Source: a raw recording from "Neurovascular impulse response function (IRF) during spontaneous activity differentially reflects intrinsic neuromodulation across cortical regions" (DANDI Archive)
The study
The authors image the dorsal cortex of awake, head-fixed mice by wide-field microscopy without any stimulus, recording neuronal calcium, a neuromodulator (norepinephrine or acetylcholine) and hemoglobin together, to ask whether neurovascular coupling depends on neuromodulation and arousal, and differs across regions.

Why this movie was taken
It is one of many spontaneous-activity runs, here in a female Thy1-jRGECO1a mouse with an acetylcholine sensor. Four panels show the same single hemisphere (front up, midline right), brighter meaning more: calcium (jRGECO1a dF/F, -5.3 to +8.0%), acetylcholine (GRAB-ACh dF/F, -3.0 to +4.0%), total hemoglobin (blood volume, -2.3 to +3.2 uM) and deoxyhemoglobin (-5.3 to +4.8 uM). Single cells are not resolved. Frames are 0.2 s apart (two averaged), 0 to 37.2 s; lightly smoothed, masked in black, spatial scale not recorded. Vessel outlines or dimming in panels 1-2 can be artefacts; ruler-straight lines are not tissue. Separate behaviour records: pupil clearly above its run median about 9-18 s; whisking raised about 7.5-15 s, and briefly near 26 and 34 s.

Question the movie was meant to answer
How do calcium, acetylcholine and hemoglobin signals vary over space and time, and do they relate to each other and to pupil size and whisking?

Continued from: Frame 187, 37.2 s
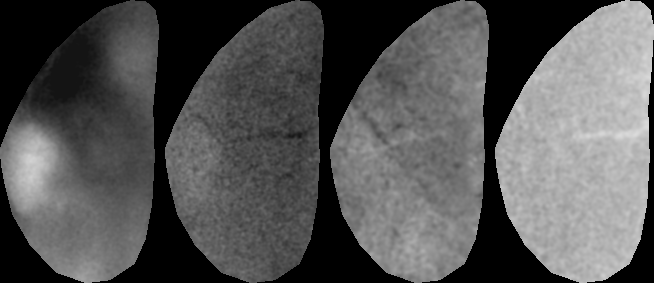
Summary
Dorsal cortex combines fast local network firing with slower, wider control of blood flow and arousal. Before the main arousal episode, lateral, anterolateral and posterolateral neurons fired in brief, shifting bursts, with one hemisphere-wide pulse at 2.2 s. During whisking, central, medial and lateral, probably somatosensory, areas fired repeatedly (8.4-9.6, 10.4-10.6, 11.6-12.2, 13.0-13.6 s), strongest at 10.6 s, while GRAB-ACh was broadly raised. Local bursts returned from about 16 s, interrupted by broader central activity around the slight or brief whisking near 21, 26 and 34 s. Calcium then fell to its lowest at 36.0 s, before a lateral surge at 37.2 s.

Blood volume followed firing by about a second: a pial tree, probably arterial, filled from 9 s and stayed full to about 14 s, and lateral and anterior tissue filled at 20.0-20.8 s. Deoxyhemoglobin changed mostly hemisphere-wide, with peaks at 28.8 and 35.6 s. The transverse vessel and its converging branches behaved like veins, swinging further in deoxyhemoglobin than the tissue around them.

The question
The movie answers partly. Calcium is focal and changes within 0.2-0.4 s, GRAB-ACh is mostly broad, blood volume is regional and slower, and deoxyhemoglobin is nearly global. Once the hemisphere-wide average is removed, blood volume in each region examined follows that region's own calcium by about 0.8-1.4 s, in and out of arousal; other recordings of this kind show a similar lag. Not every burst fits: the 26.6-27.0 s surge was followed by a fall in blood volume.

In 1.5 s averages GRAB-ACh tracks whisking closely (r about 0.8): every rise, at 2.2, 8-14, 21, 25-27 and 33-34 s, falls during or near raised whisking, some of it slight. The pupil matches best about 1.5 s later, as expected if it dilates after movement [PMC13326863]. Yet GRAB-ACh also follows calcium (r 0.89) and mirrors deoxyhemoglobin (r -0.90) without delay, and midline blood volume drops with whisking as if the brain moves. What remains of the sensor signal after allowing for calcium and deoxyhemoglobin no longer follows whisking. Acetylcholine's effect on coupling therefore cannot be judged from this single run.

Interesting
First, lateral and anteromedial, probably sensory and motor, areas rise and fall together (19.2-20.6 s), while the anterolateral group sometimes fires as the lateral one falls silent (17.4-18.0, 31.8 s) and sometimes with it (1.2, 4.8, 18.2 s). The pairing is clear, the alternation is not a rule, and the mechanism is a guess: connected areas may excite or suppress each other, or a wave may travel between them. Silencing one area optogenetically while imaging the others would test it.

Second, deoxyhemoglobin swings from its low to a high about 2 s later around both brief whisking bouts (26.8 to 28.8, 33.6 to 35.6 s), and stays raised as blood volume recovers. Transit delay explains part; slow flow, or breathing, which changes oxygenation across mouse cortex [PMC6893036], may explain the rest. I am moderately sure of the pattern, less of its cause; recording respiration, arterial oxygen and laser-speckle flow would separate these.

Third, the pial tree at 9-10 s fills beyond the strongest calcium patches. Dilation may be conducted along vessel walls, as endothelial gap junctions allow [PMC12337775], or driven by arousal. Confidence is moderate, mainly from one event; two-photon diameter measurements along the tree, with blocked endothelial conduction or basal forebrain silencing, would help distinguish them.

